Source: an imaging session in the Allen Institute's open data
# Fast motion turns down most of the inhibitory cells in upper visual cortex, and turns up a few

A strong visual stimulus is expected to recruit cortical inhibition. In this mouse's primary visual cortex, high-contrast stripes drifting at eight cycles per second did nearly the opposite. Of 585 inhibitory neurons, 505 became less active. Only 21 were clearly excited, and 18 of those lay at two neighbouring depths, 214 and 246 µm below the surface. When the stripes gave way to six minutes of blank screen, the roles reversed: the few fell quiet and the many reached their highest sustained activity of the hour.

The visual input here seems to decide which cells supply inhibition, as well as how much they supply. The animal's internal state makes a different selection from the same population. Walking recruited most of the cells, while a few bouts of slow waves during stillness recruited one particular eighth of them.

## The circuit and the experiment

Cortical inhibitory neurons, or interneurons, come in several families. Parvalbumin (PV) cells inhibit the cell bodies of excitatory neurons and tend to follow local activity. Somatostatin (SST) cells inhibit dendrites and most other interneurons. VIP cells mainly inhibit SST cells, and neurogliaform cells, common near the surface, provide slow and diffuse inhibition. Earlier work shows that SST cells favour high contrast, whereas VIP cells favour low contrast and are suppressed by strong gratings (Millman et al., 2020, eLife).

This six-month-old male mouse expressed the calcium indicator jGCaMP8s in interneurons without regard to family, so every family name attached to a cell below is a guess. A two-photon microscope followed eight planes, each 400 µm wide, from 54 to 334 µm deep, about 11 times a second for 63 minutes. That range runs from layer 1 to roughly the top of layer 4.

The mouse watched passively. Gratings drifted in one of eight directions for 2 s, separated by 1 s of grey, for 1,093 presentations in all. Occasional trials were left blank. One series varied contrast from 5 to 80% at a drift rate of 1 Hz. Another varied the rate from 1 to 15 Hz at 80% contrast. Both series ran twice, with six minutes of grey in the middle. The mouse walked for only 2% of the session, and the numbers describe the stationary animal unless stated otherwise.

Two things about the stimuli had to be recovered from the cells. The logged times were 20 s early, and stimulus selectivity appeared only once they were shifted. The contrast and rate of each trial were also inferred, from the order of numbered conditions. Cells oscillating in step with the stripes confirmed 1, 2 and 4 Hz; the 8 and 15 Hz labels follow from that order.

Activity is given as fluorescence above a cell's baseline (% ΔF/F), and differences as percentage points. A response is the change from just before a grating to its last second.

## 1. At 8 Hz, a few cells rise while the rest fall

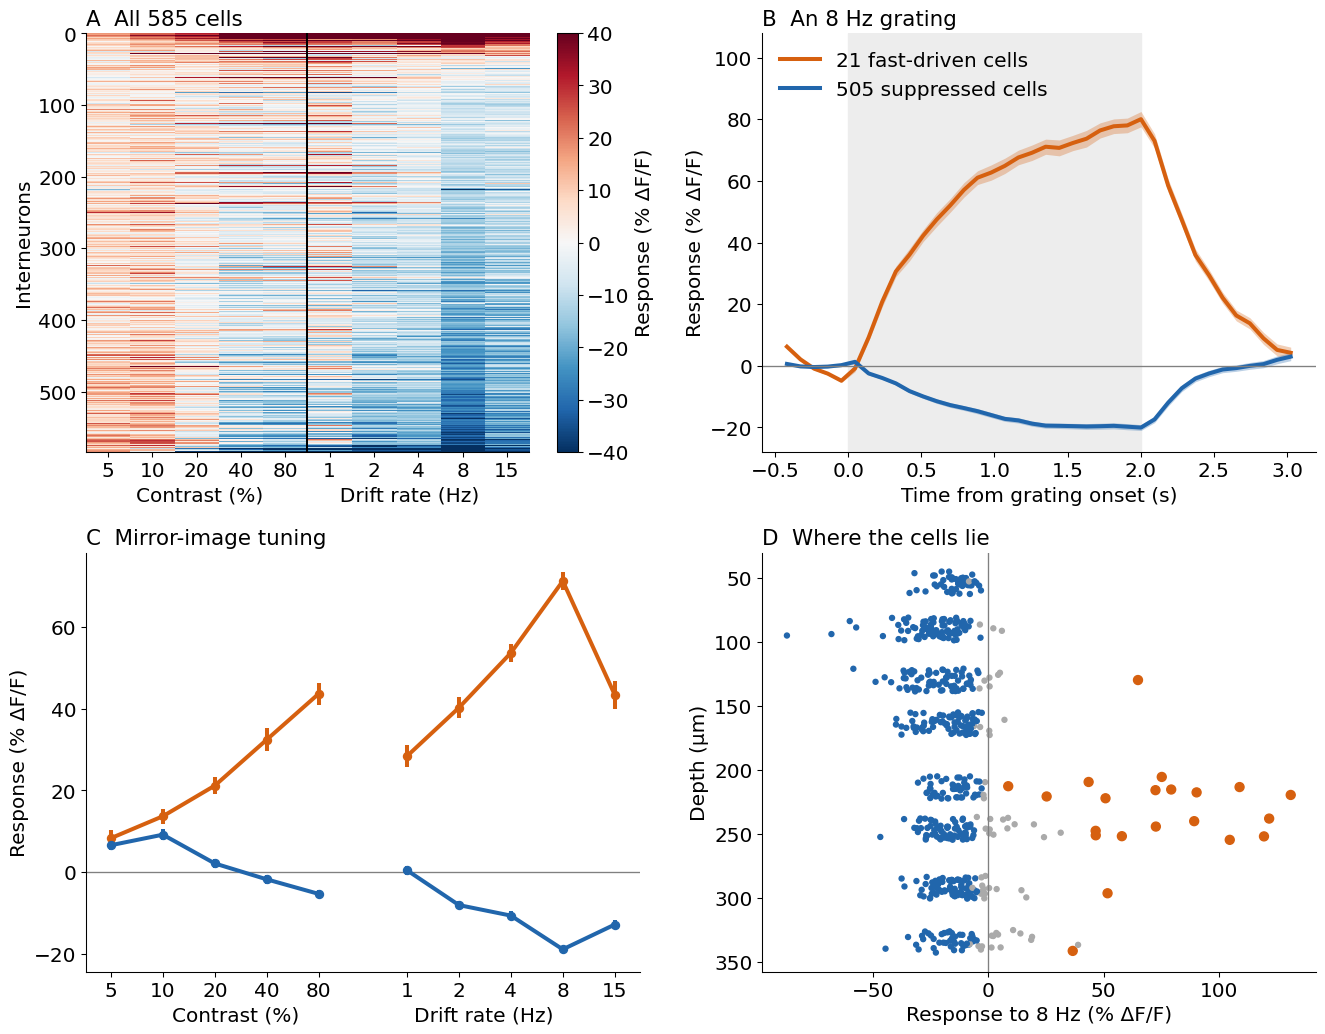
The fraction of suppressed interneurons grew with drift rate: 21% at 1 Hz, 59% at 2 Hz, 68% at 4 Hz, 86% at 8 Hz and 83% at 15 Hz (panel A). At 8 Hz the suppressed majority fell by 19 points on average. It fell for all eight directions and on 94 of 95 trials. Of the 96 cells that rose more for a 1 Hz grating than on blank trials, 52 were suppressed when the same grating moved eight times faster.

The 21 excited cells, called fast-driven here, rose by 71 points. Both groups covered half of their change in 0.4 to 0.5 s (panel B). The later climb of the fast-driven cells probably reflects accumulating calcium, since their estimated firing peaked within about half a second. Their tuning was a mirror image of the majority's (panel C). They grew steadily with contrast, peaked at 8 Hz where the majority reached its trough, and weakened at 15 Hz where the majority partly recovered. They made up 12% of the cells at 214 and 246 µm and under 1% elsewhere (panel D).

The division held up in fresh trials. All 19 cells excited during the first drift-rate series were excited again half an hour later, and 18 peaked at 8 Hz. Of 492 cells suppressed the first time, 491 fell again. The surrounding mesh of inhibitory axons and dendrites, the neuropil, also dimmed by 10%, but it cannot account for the result. Cell bodies lost about twice as much light as their surroundings, and 80% of all cells remained suppressed with the entire neuropil signal subtracted. That dimming may hide weakly excited cells, especially deep ones: a looser count gives 39, with 25 at those two depths and 10 deeper still.

The fast-driven cells may be SST cells, which also prefer high contrast and respond well to large gratings (Bugeon et al., 2022, Nature). The simplest guess is that they inhibit the other interneurons and also reduce the local excitation that sustains them. Suppression that lowers excitation and inhibition together is known from large stimuli and is expected of strongly recurrent circuits (Obeid and Miller, 2025, eNeuro).

From trial to trial, however, the seesaw was weak. Larger responses in the fast-driven cells did not go with deeper suppression at 8 Hz (r = 0.05), and did so only slightly across 4 to 15 Hz (r = −0.14). In the contrast series the two groups fluctuated together (r = 0.34). Shared neuropil light may mask some opposition, as subtracting all of it gives −0.09, −0.27 and 0.22. A loss of drive from the thalamus or from excitatory neurons could also explain much of the suppression. The breadth is surprising either way. Bugeon and colleagues found most interneuron families predominantly excited by gratings, and 86% is far too many to be VIP cells alone.

## 2. Slow, strong gratings divide the population by depth

At 80% contrast and 1 Hz in the contrast series, 50% of the 294 cells above 200 µm were suppressed and 10% were excited. Among the 291 deeper cells, 13% were suppressed and 27% excited. The same grating in the drift-rate series suppressed 29% above and 10% below. Deep cells are dimmer and more contaminated by neuropil, and allowing for brightness shrinks the gap by about a third. Among the brighter cells it was still clear: 61% suppressed above against 33% below. The known concentration of VIP cells near the surface, with more PV and SST cells beneath, would produce such a gradient.

Faint gratings seemed at first to be excellent stimuli. Contrasts of 5 and 10% raised activity in 58 and 72% of cells, lifting the population by 6 and 9 points. But on 23 occasions when no grating came at all, the population rose by 8 points over the same interval. Only 5 and 12% of cells responded more to these faint gratings than to nothing. Much of the apparent preference for low contrast is thus probably recovery from the previous stimulus, although so few blank trials could miss a small true response.

## 3. The majority is most active when the gratings stop

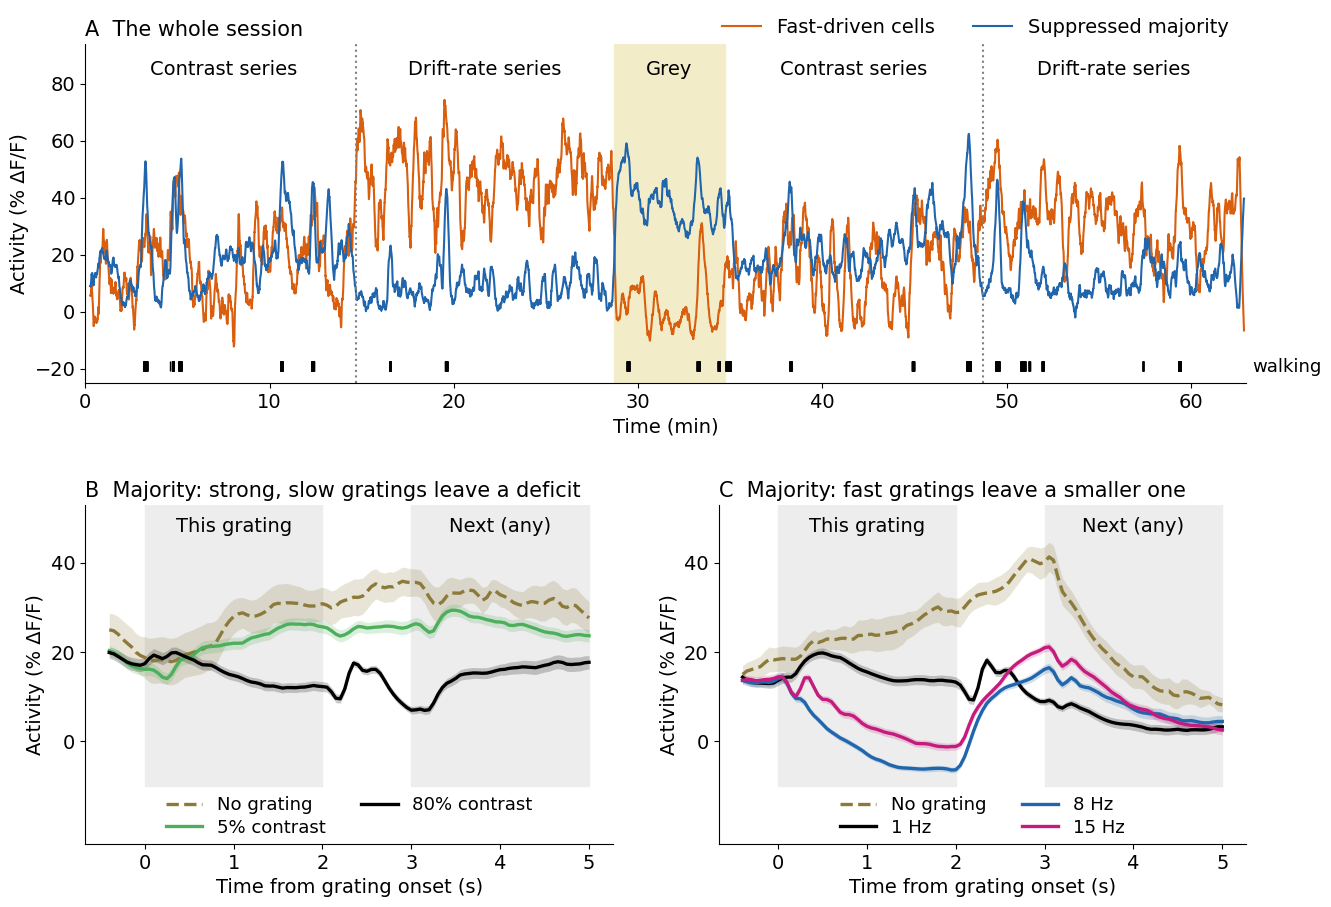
During the long grey period the majority averaged 37% ΔF/F, against 14% across the grating series (panel A). The fast-driven cells dropped from 26% to about zero. Of all cells, 58% were more active on grey than at any contrast or drift rate, averaged over directions. For 31%, grey beat even their best single grating.

The switch was quick and the decline slow. The majority went from 6% in the last minute of gratings to 40% within 2 to 4 s. It reached 52% after 15 to 35 s and was still at 33% in the final two minutes. Movement was not the cause, since the difference was just as large when the wheel was at its stillest. Even one blank trial was enough to lift the majority to 31% within 2 to 4 s, in much the same pattern across cells (r = 0.75).

The simplest reading is that the gratings hold these cells down and any pause releases them, perhaps with an overshoot. Their ordinary resting level is uncertain. In the 26 s before the first grating they stood at only 12%, but baselines are unreliable there, and their absolute brightness was close to that on grey. Arousal may contribute too. Rapid shared fluctuations shrank by 39% on grey, nearly to their size during walking, so the end of the gratings may have alerted the mouse. No pupil measurement was available to decide.

The grey period kept much of the structure seen during stimulation. Pairs of cells that fluctuated together on grey also fluctuated together across repeats of a grating (r = 0.62 across pairs). They tended to share stimulus preferences too (r = 0.38). The opposition between the two groups, however, needed a stimulus. Their responses were opposed across the 80 grating conditions (r = −0.66), yet on grey they tended to rise and fall together (r = 0.40). Much of that agreement may be shared light and not common input, since it fell below 0.2 with the entire neuropil signal subtracted.

## 4. The majority recovers faster from fast gratings than from slow ones

The majority carried the previous grating into the next trial. After a slow grating at 80% contrast, its activity during the next grating was 10 points lower than after one at 5% (panel B above). The effect had shrunk to 3 points one trial later. It was mostly a shift in level, already present before the next grating appeared.

Fast gratings suppressed these cells far more deeply, yet left a smaller deficit (panel C). The majority ended an 8 Hz grating at −6% ΔF/F and recovered to 14% by the end of the one-second gap. After 15 Hz it went from −1% to 19%. After 1 Hz it went the other way, from 13% to 10%. Early in the next grating, activity was 5 points higher after 8 Hz and 7 points higher after 15 Hz than after 1 Hz. Lingering calcium cannot explain this, because the order of the traces reverses. Recovery was incomplete at every rate, however: after the 11 blank trials in this series the majority stood at 40%. The fast-driven cells reached much the same level whichever grating had just been shown.

Two processes may be at work. Slow, strong gratings may tire the excitatory pathway, for example through synaptic depression, leaving less drive afterwards. Fast gratings may hold the network down in a way that starts to lift as soon as they end. Both depressing and sensitizing forms of adaptation are known in these interneuron families (Heintz et al., 2022, Nature Communications). The history effect showed no sign of orientation-specific fatigue: repeating an orientation did not weaken the population's pattern for it.

## 5. Some bouts of slow waves recruit their own set of interneurons

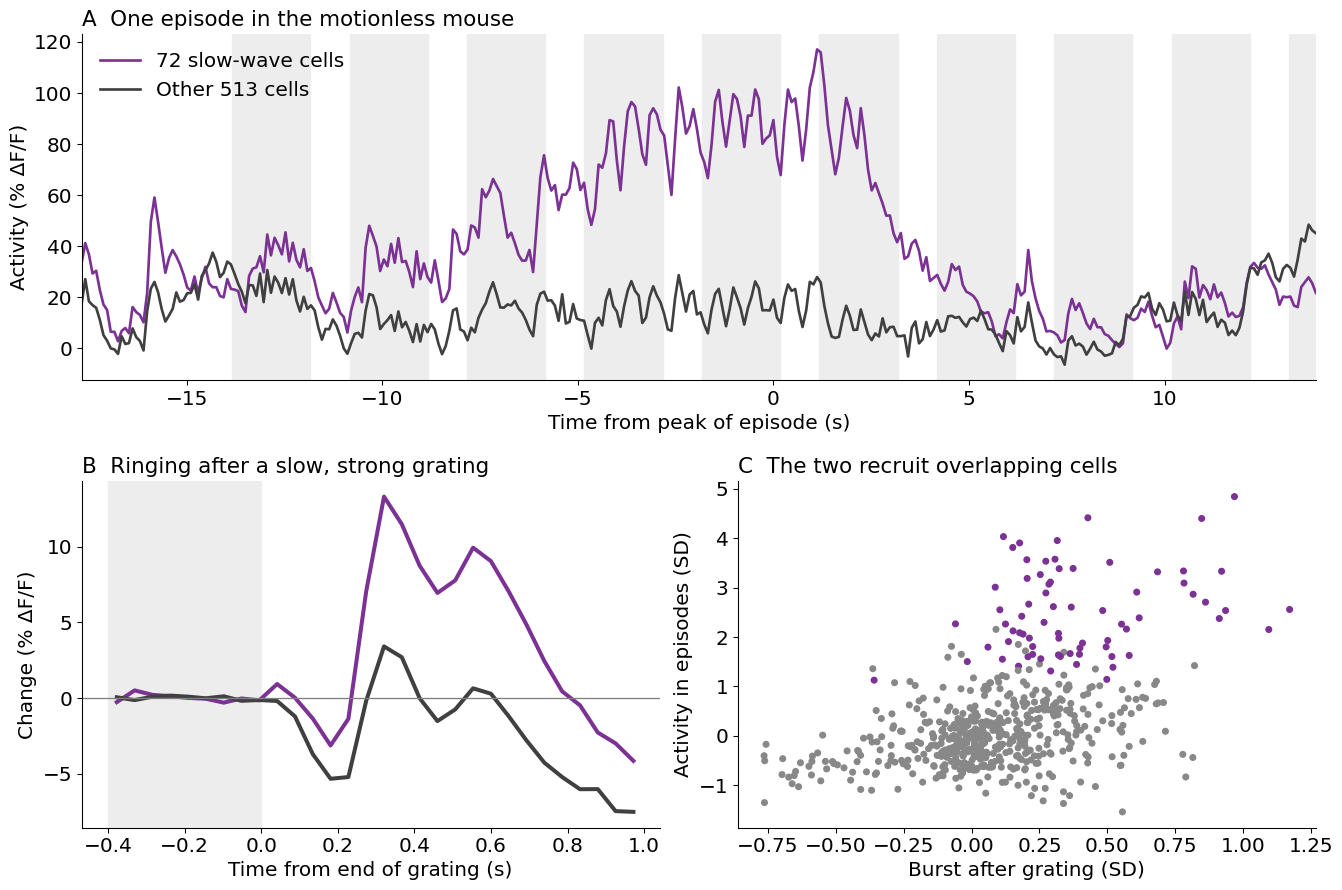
The whole field often broke into waves at 1 to 2 Hz while the mouse sat still. Four times, at about 8, 22, 42 and 45 minutes, one set of cells surged with them. Each episode lasted 9 to 12 s and ran on through gratings and gaps alike (panel A). The 72 cells strongly active in all four, 12% of the population, climbed from their usual 13% ΔF/F to 77%. They occurred at all eight depths, and 68 of them belonged to the majority suppressed at 8 Hz. The other cells rippled with the waves but gained nothing on average, at 16% against their usual 18%.

The pattern across cells was almost identical from one episode to the next (r = 0.88 to 0.91), and at least 87% of the cells active in any three joined the fourth. A shift in focus is an unlikely explanation, since no comparable group dimmed. Waves alone were not enough, though. In 19 other bouts of similar size, identified from the neuropil, these cells usually rose more than the rest but averaged only about 20% ΔF/F.

The same cells stood out in a briefer event. When a slow, high-contrast grating ended, the population dipped at 0.2 s and then peaked at about 0.33 s and more weakly at 0.56 s, suggesting a ringing near 4 Hz (panel B). On trials well away from the episodes, 92% of the slow-wave cells joined the first burst, against 42% of the others. Their bursts averaged 10 points against 1. Across all cells, burst size predicted recruitment in the episodes (r = 0.46; panel C). Around walking bouts the ringing in the neuropil was about half as large.

Rhythms near 5 Hz that outlast a stimulus are known in mouse visual cortex and are promoted by familiarity (Gao et al., 2021, Journal of Neuroscience). Certain subtypes, probably PV basket cells and some SST cells, are most active in resting, oscillatory states (Bugeon et al., 2022). The episodes may be moments of drowsiness, although abnormal synchrony cannot be excluded without an electrical recording. These cells may be especially sensitive to synchronized bursts of input, whatever their source. They are not purely cells of rest, because walking also raised them by 18 points.

## 6. Walking lifts most of the population

The mouse made 19 slow walks, typically lasting 7 s. Walking raised activity in 73% of the interneurons and lowered it in about 3%. The majority gained 32 points relative to the preceding seconds. The fast-driven cells gained 9, or 18 when compared with all still periods. A broad rise fits earlier reports that locomotion during visual stimulation increases activity in several families, SST cells included (Dipoppa et al., 2018, Neuron). It probably reflects neuromodulation together with added excitation.

How much a cell gained from walking said nothing about its response to 8 Hz (rank correlation 0.02). Nor did fidgeting produce the suppression, which was just as deep on the stillest half of the trials. Only three 8 Hz gratings coincided with walking, too few to show whether the suppression survives it. Sustained running, which this mouse never did, might change the picture.

## 7. Preferences last the hour, and direction survives suppression

Cells kept their tuning across the 34 minutes between repeats of a series. The median cell's early and late curves correlated at 0.89 for drift rate and 0.84 for contrast, against about 0.6 between different cells, whose curves are often alike. This held although the focal plane drifted by 5 to 8 µm.

Direction mattered to 82% of cells, but much of that tuning was shared: 64% of the tuned cells preferred the same axis of motion, out of four, as did the neuropil. Of the cells tuned in the first half, 71% kept their preferred axis in the second, where the shared bias alone would give about 40%. Direction curves were about as similar between early and late trials as between randomly divided trials (0.75 against 0.77). Interneurons that pool many excitatory neighbours would be expected to inherit a stable common bias of this kind.

Suppression weakened the information without erasing it. Population patterns from one half of the session identified the direction in the other half on 86% of trials at 1 Hz and 62% at 8 Hz, where chance is 12.5%. The majority on its own fell from 74% to 33%, whereas the 21 fast-driven cells alone reached about 75% at 8 Hz. With most of the network turned down, these few cells gave the clearest signal of which way the stripes moved.

## What remains open

These results come from one patch of cortex in one mostly stationary mouse. Calcium follows firing imperfectly, particularly in fast-spiking cells, and no excitatory neurons were recorded. Fewer active interneurons therefore need not mean less effective inhibition, since a small number of widely connected cells could outweigh the rest. The session does make two testable predictions. The fast-driven cells of lower layer 2/3 should prove to express somatostatin. If they cause the suppression, silencing them should release the other interneurons during an 8 Hz grating; if it does not, the cause lies elsewhere, most likely in the excitation that reaches them.

